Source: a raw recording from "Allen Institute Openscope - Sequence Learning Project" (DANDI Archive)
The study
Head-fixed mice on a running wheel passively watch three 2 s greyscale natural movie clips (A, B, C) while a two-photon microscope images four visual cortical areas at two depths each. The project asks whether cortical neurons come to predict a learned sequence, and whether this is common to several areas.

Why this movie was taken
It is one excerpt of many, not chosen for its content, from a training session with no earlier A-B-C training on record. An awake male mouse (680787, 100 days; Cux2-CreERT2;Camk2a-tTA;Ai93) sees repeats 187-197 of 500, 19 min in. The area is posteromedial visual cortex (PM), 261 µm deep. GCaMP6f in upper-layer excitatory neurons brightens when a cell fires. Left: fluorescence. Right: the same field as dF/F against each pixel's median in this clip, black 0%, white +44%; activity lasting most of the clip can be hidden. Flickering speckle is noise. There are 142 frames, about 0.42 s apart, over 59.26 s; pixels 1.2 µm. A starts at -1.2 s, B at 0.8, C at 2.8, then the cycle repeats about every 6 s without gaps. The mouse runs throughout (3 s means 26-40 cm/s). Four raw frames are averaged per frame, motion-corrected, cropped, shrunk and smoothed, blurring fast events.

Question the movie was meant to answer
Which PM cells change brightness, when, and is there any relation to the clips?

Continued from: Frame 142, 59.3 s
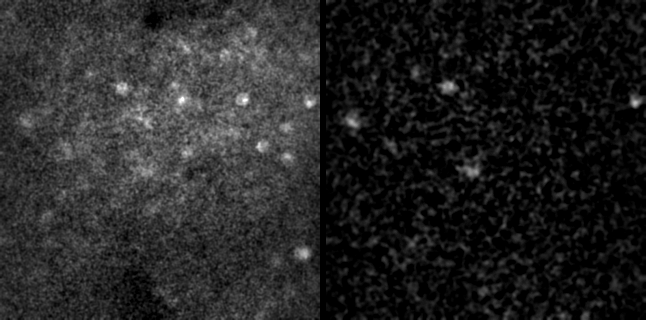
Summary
In PM, spikes in upper-layer excitatory neurons admit calcium, which binds GCaMP6f and brightens the soma; short transients here lose about half their signal in 0.4 s and most of it within a second. Firing depends on visual input, local circuits and running state. Activity stayed sparse: at most times a few neurons burst while most stayed near their medians, and almost none was active at 24.8 s. Within this shifting activity, some neurons returned to their own clip phase. A soma by the upper dark area rose 1.2-1.5 s into A in seven of the nine complete As, strongly at 18.1, 30.3, 36.1 and 42.0 s; a lower-edge cell joined it in the first three of these. A flank neuron fired late in C or at A onset in seven of ten cycles (16.8-58.8 s). A far-flank cell fired 0.3-0.9 s into C in about seven of ten. Two neighbouring flank cells fired together at the A-to-B changes at 42.9 and 48.8-49.2 s. Other strong bursts did not repeat. Resting somata kept their contrast throughout, so focus shifts explain little.

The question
The movie shows which neurons brighten, when, and that a minority are related to the clips. Of 132 active spots, 40 kept a clip phase better than cycle-shuffled traces at the 5% level, where about 7 are expected, and the effect was largest at a 6 s period. The same test found no excess (7 of 182) in a recording of this field with the clips in random order. Field brightness did not follow the cycle, and running was steady and high, though its 3 s averages cannot exclude all running effects. Responses were unreliable: the best cells skipped two or three cycles, and many strong cells, such as the edge neuron at 41.6, 51.7 and 58.4 s, showed no significant phase. A fixed order without blanks cannot separate responses to images from position in the sequence, and ten cycles without a pre-training comparison cannot show learning or anticipation.

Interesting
1. The isolated-pair neuron fired at two points of the cycle: 0.7-1.2 s into A (0.0, 5.5, 17.7, 47.5 s) and at the start of C (2.9, 39.1, 45.0 s). Shared features in the two clips, gated by an internal state, could explain this. Confidence is moderate for the phases and low for the cause. Testing all 500 repeats against running and pupil size, then reordering the clips, would check it.

2. Its partner stayed bright, its raw signal varying by only about 5%. Steady firing, high GCaMP6f expression or altered calcium handling could explain this; nuclear-filled GCaMP6 cells respond weakly and decay slowly [PMC4846379]. The steady brightness is clear; the cause is not. Targeted electrical recording, with checks for nuclear filling, would separate these. Another resting-bright soma burst at 47.5 s, so brightness need not mean silence.

3. The late-C flank neuron began to rise before A each time. Late-C images or expectation of A could drive it. Presenting C before other clips or a blank would separate them. In a recording of this field two days later, with the mouse still, the late-A cell again responded mainly in A, in five of ten As, which suggests that its preference was not due to running.

